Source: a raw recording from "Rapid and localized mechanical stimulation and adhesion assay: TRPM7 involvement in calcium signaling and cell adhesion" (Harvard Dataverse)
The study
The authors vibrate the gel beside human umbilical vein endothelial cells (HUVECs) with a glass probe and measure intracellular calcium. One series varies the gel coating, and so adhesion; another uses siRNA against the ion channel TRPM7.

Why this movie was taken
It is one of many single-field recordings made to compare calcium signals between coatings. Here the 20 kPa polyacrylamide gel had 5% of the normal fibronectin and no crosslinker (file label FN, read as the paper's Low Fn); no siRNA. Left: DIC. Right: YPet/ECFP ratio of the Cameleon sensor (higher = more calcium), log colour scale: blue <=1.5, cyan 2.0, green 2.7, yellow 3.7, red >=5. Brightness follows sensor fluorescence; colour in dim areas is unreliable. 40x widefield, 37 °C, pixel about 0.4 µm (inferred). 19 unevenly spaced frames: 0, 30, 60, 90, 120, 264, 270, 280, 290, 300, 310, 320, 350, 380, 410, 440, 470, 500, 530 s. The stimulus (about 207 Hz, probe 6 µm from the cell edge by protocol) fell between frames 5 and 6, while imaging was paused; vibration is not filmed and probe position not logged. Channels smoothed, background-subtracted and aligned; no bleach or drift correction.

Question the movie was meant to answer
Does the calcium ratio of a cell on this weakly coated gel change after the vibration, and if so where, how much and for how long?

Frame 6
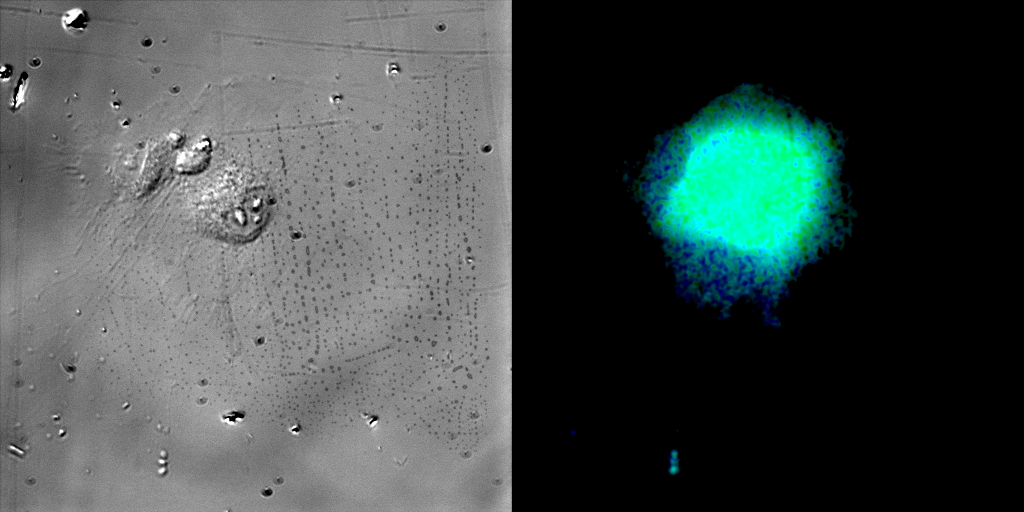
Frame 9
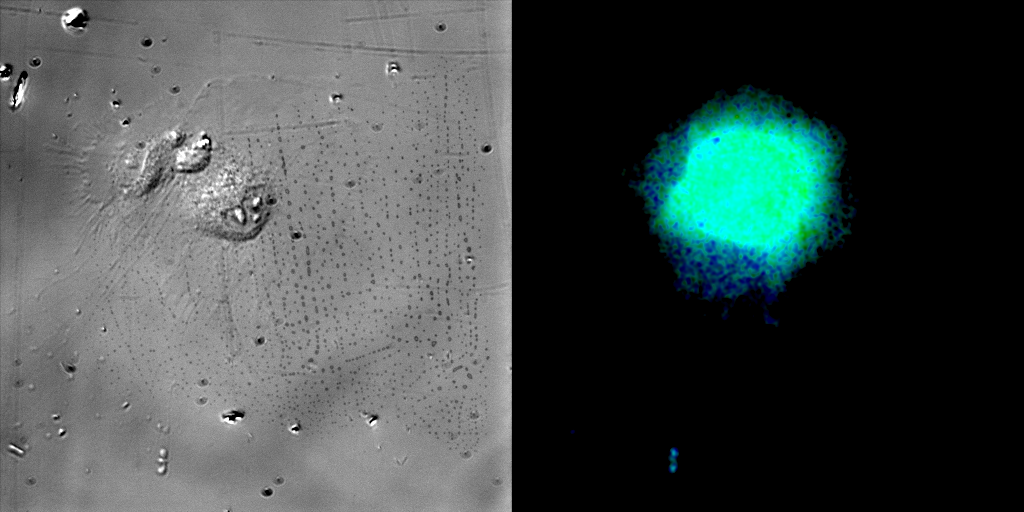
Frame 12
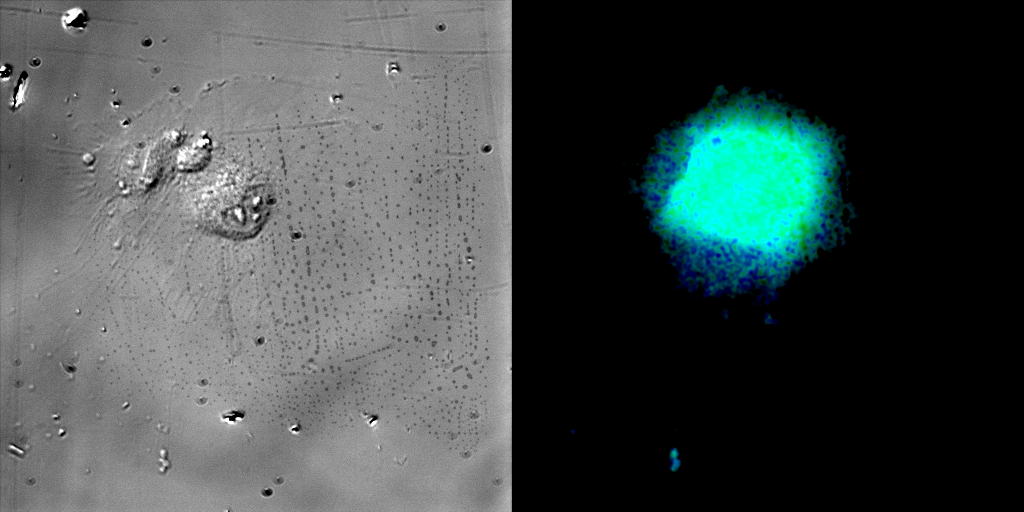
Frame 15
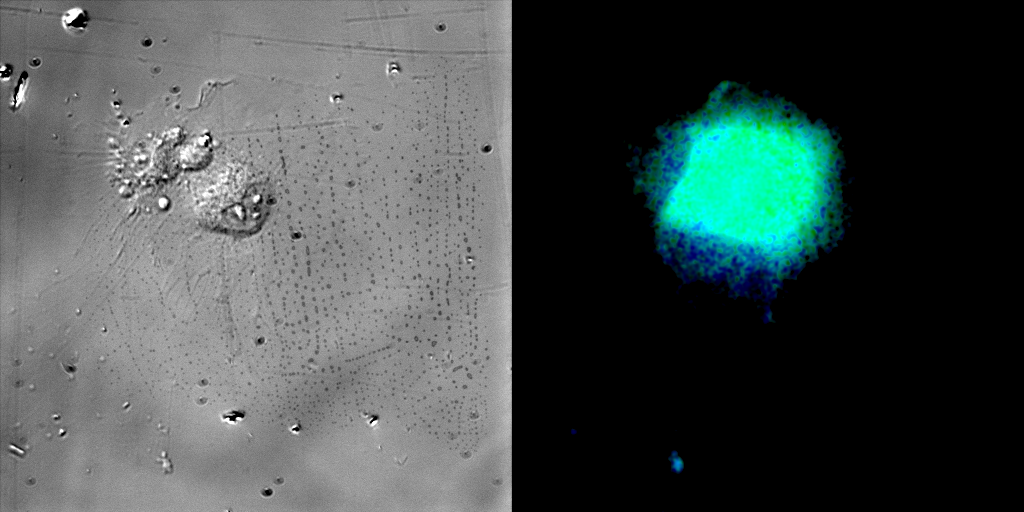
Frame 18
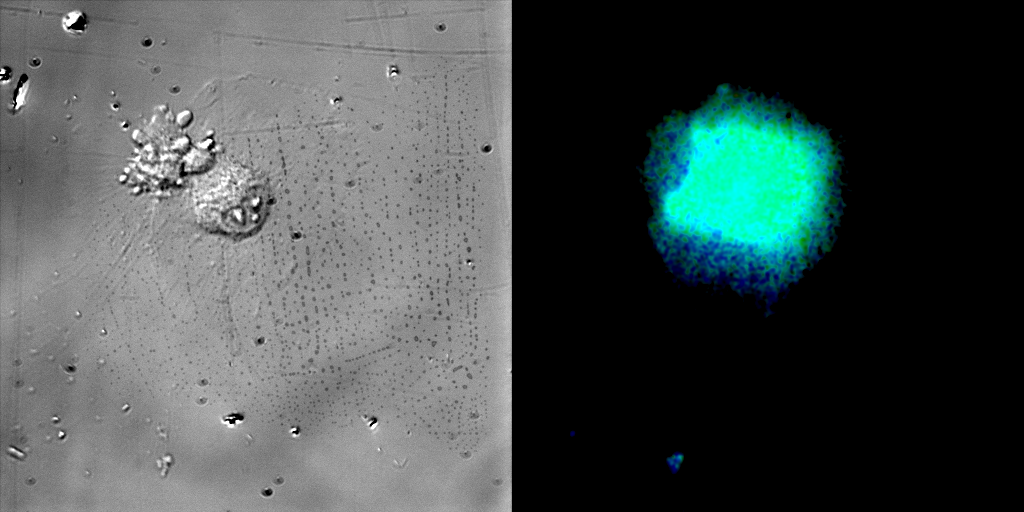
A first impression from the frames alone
The mass goes from radial spikes to a compact blebbing cluster within about 4-5 minutes of the first post-stimulus frame. The frames show a flat granular mass before the stimulus, radial spikes at its outer margin in frame 6, single round blebs at frames 10-12, crowded blebs by frames 14-15 and a rounded grape-like cluster by frame 19. Large blebs vanish between consecutive late frames, so the membrane is being pulled back as well as pushed out. Bleb growth and retraction are known to depend on actomyosin contraction and cortical weakening. Apoptosis, injury by the probe or light, loss of grip on sparse fibronectin, or chance could each be the cause. The first new sign, the spikes, already follows the unfilmed gap, so a link to the vibration is possible but untested. This is the largest change in the movie, and the experiment was not designed to look for it.

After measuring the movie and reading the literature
Unlabelled neighbour cell collapses into a blebbing cluster
In one recording, a flat cell without visible sensor beside the recorded endothelial cell pulls in its edges and becomes a grape-like ball of bubbles in about four minutes; it looks like an ordinary dying cell, and neither death nor a link to the vibration could be tested.

What could not be tested comes first: there is no death marker, inhibitor, film of the stimulus, probe position or unstimulated field, and the recording stops at 530 s. Cause and mechanism are inferred from the appearance of one cell in one of six movies.

Before the stimulus that cell is flat: a thick granular centre touching refractile bodies, with a thin sheet spreading left. At 264 s its margin carries radial spikes. At 300-320 s single blebs appear, by 380-410 s they crowd the surface, and at 530 s the cell is a compact cluster.

Measurement supports the sequence. The blob index rises from 26-31 to 51-58 and then falls. DIC correlation between consecutive frames drops from about 0.9 to 0.05-0.28, while the target stays above 0.8 except across the gap. On the clearest ray the edge goes from about 67 px to 59 px across the gap and 46.5 px at 350 s.

The first reading needs two corrections. The mass is a separate spread cell with no visible sensor signal; that it is an uninfected HUVEC is inferred. And the spikes are not cleanly new: faint serrations lie on its margin in frames 3-5, and a second, weaker ray had already moved in 5.5 px.

The best explanation is apoptotic-type contraction and blebbing of a poorly attached cell, about 0.55. The nearest paper opened describes DIC films of dying fibroblasts in which caspase-cleaved ROCK1 drives contraction and blebbing. Non-apoptotic blebbing is a serious rival, about 0.25: some blebs vanish within 30 s, and published retraction times are 22 s for dynamic and 64 s for apoptotic blebs, in stem cells. Necrotic swelling fits less well because the cell contracts.

A link to the vibration is possible but weak. Zero of five other stimulated fields show such blebbing, though none was seen to hold a matched neighbour. The change across the gap is larger in three of those five, and the target itself changes more there than this cell does. The target's bright core shows no ratio change; its dim edge was not measured.

Could processing have made it? All 19 frames were used, and no projection or time-averaging is described. Smoothing applied to fluorescence, not DIC. Refocusing and lighting can sharpen frame 6, and a shift affects frames 18-19, but neither makes the blebs of frames 10-17.

The text read in the paper does not report it. Endothelial blebbing through ROCK and myosin is known from drug treatment. What remains is one clear example of a known process, and a caution that a neighbour in such a field may be dying.

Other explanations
1. Triggered by probe or vibration (may still end in apoptosis): about 0.25 as trigger. For: the clearest ray is nearly still before the gap, moves about 7.5 px across it and keeps retracting; spike rms doubles across it. Against: 0 of 5 other stimulated fields show it; another ray moved in 5.5 px before the gap; serrations in frames 3-5; refocus or lighting change at frame 6; 144 s gap; probe position unlogged. The target's bright core shows no ratio change (hue 0.458-0.469 before, 0.459-0.472 after), though that says little about the neighbour, and a response in the dim periphery was not measured.
2. Non-apoptotic dynamic blebbing during loss of adhesion: about 0.25. For: turnover within 30 s; PMC6414319 gives mean retraction 22 s for dynamic and 64 s for apoptotic blebs, which if anything favours this rival, but in another cell type and below our sampling. Against: no re-spreading before the end.
3. Necrotic swelling or membrane injury: about 0.1. Against: the cell contracts and blebs turn over. Dye entry untested.
4. Mitotic or post-mitotic rounding: about 0.05. Against: no smooth ball, no division seen.
5. Phototoxicity: not excluded as contributor; the sensor-bearing target in the same light does not bleb.
6. Focus, drift or illumination artefact: affects frame 6 and frames 18-19; rejected for the blebbing in frames 10-17.
(Trigger and mode-of-death probabilities overlap.)

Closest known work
Nearest opened: PMC8087448 (matching passages): DIC time-lapse of TNF/cycloheximide-treated fibroblasts contracting and blebbing, dependent on caspase-cleaved ROCK1. Same morphology as described and minutes scale; differs in induced death, cell type and markers. What is left as new: only that one such event occurred beside a stimulated HUVEC on a weakly coated gel.
PMC7339229 (passages): microtubule-depolymerising drugs cause contraction and Rho/ROCK/MLC2- and FAK-dependent blebbing in human endothelial cells including HUVEC; drug, not vibration.
PMC6414319: dynamic versus apoptotic blebbing in poorly attached human embryonic stem cells, with retraction times; different cell and setting.
Not opened, abstract only: PMC5562711 (ROCK-1-linked non-apoptotic endothelial blebbing in diabetes); PMC12338662 (histone-induced endothelial membrane deformation); PMC9016622 (compression reduces thrombin-induced blebbing in cancer cells, opposite in direction to a vibration trigger).

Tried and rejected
1. A frame-6 texture or correlation jump as stimulus evidence: rejected; it is larger in 3 of 5 other movies.
2. Reading calcium in the blebbing cell: rejected; no sensor pattern there, and the glow over it looks like spill from the target.
3. 'Retraction already under way before the gap': undecided. Against: the clearest ray moved 1 px in 120 s and spike rms fell. For: another ray moved in 5.5 px, coarse kymographs show inward-moving features, and correlation in the margin fell from 0.75 to 0.61 over frames 1-5.
4. A first area threshold saturated on background and was replaced by a stricter one. The 40-px texture-rise measure is confounded by brightness changes at frame 6 and was not used for comparison.
5. 'Sensor glow falls as it blebs': withdrawn; the fall is not monotonic and the main drop coincides with the frame-18 shift.

